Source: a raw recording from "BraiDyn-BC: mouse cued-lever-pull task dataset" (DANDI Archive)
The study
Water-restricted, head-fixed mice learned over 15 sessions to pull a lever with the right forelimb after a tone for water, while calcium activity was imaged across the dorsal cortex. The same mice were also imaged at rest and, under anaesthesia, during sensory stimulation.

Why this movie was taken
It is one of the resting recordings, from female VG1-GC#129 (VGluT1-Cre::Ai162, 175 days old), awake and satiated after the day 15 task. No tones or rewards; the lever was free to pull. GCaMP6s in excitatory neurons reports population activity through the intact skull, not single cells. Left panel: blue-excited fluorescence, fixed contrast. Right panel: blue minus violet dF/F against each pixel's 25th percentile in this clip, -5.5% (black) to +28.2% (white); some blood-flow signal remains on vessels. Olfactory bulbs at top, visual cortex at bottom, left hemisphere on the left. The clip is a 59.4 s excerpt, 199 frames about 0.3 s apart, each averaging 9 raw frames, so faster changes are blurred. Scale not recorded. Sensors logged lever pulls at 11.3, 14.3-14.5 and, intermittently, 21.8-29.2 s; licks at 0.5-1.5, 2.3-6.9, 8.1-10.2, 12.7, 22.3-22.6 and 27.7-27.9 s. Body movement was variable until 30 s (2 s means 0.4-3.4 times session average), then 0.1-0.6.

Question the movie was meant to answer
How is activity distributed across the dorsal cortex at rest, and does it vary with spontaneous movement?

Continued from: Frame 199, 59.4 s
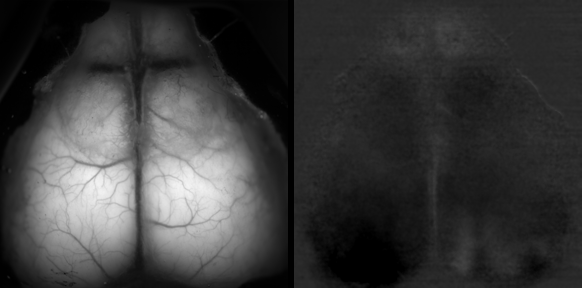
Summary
Excitatory neurons across the dorsal cortex share thalamic, callosal and arousal-related inputs, known from other work, but each region also has its own drive. GCaMP6s reports their pooled calcium, so falls lag the end of firing. While the body moved (0-16 s), lateral somatosensory and anterolateral frontal populations were active through lick bouts (1-10 s). Paired medial patches, probably limb and trunk cortex, took over around the lever pulls (11-16 s). Activity collapsed as the body settled near 16 s and stayed low or regional until 22 s. Broad bilateral states followed at 22.5-23.4 s and 26.7-28.2 s, separated by a trough at 25.5 s, while retrosplenial cortex lagged. As the body settled again, activity collapsed at 30.0-30.6 s, ending lowest in visual cortex. Smaller, shifting networks followed: frontal and visual (32.4 s), left lateral somatosensory (35.4 s), midline (39.3-39.9 s), a brief limb, medial frontal and bulb activation with a small body movement (43.2 s), then visual volleys and troughs until left visual cortex fell largely alone (59.4 s). The olfactory bulbs sometimes joined cortex and sometimes opposed it.

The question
Partly. Resting activity is regional and mostly bilateral: somatosensory, visual, anterolateral frontal and midline territories rise and fall as recognisable units (15.9, 24.9, 32.4, 39.9 s), with clear asymmetries (35.4, 59.4 s). It does vary with movement. Mean cortical signal and body movement rise and fall together (rank correlation 0.87 over 2 s bins), and activity dropped at each of three settlings, near 16, 24 and 30 s. But logged actions explain only part. The second broad state began at 25.8 s, before its lever pull; lateral somatosensory cortex was active without licks (19.2-21.0, 34.5 s) and limb patches without pulls (36.6, 45.6 s). A few transitions in one mouse cannot separate movement from arousal, and in comparable clips from two other mice the correlation was moderate in one (0.51) and absent in the other (0.04). Whisking, pupil and breathing are not shown, and blood flow may distort the troughs.

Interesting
1. Visual cortex fires in brief volleys, often within one 0.3 s sample (7.2, 50.4, 57.0, 58.5 s), and falls abruptly on both sides (7.5, 30.3, 51.0 s) or mainly on the left (59.4 s). Eye or eyelid movement, visual input or local inhibition might cause this; saccades drive visual cortex in other mice (PMC9534749). I am confident of the jumps and drops, unsure of the cause. Eye video, recordings in darkness and visual-cortex electrodes would test it; the violet channel would check for blood-flow contributions.

2. Midline retrosplenial, medial visual and medial frontal populations form paired strips at 39.3-39.9 s, perhaps a rest network; retrosplenial and medial visual cortex lag in movement states. Confidence is moderate, because the full pattern appeared once. Seed-based correlations across resting sessions, split by movement, would test it.

3. The bulbs fall below baseline as frontal and visual cortex recover (32.4 s) and rise while somatosensory cortex sinks (41.1 s), but surge with limb and medial frontal cortex during a small body movement (43.2 s) and fall with cortex at 15.9 s. Sniffing may set their timing, with movement or arousal sometimes coupling the two. I am confident that coupling varies, but the sniffing link is a guess. Nasal airflow recording and unilateral naris block would test it.

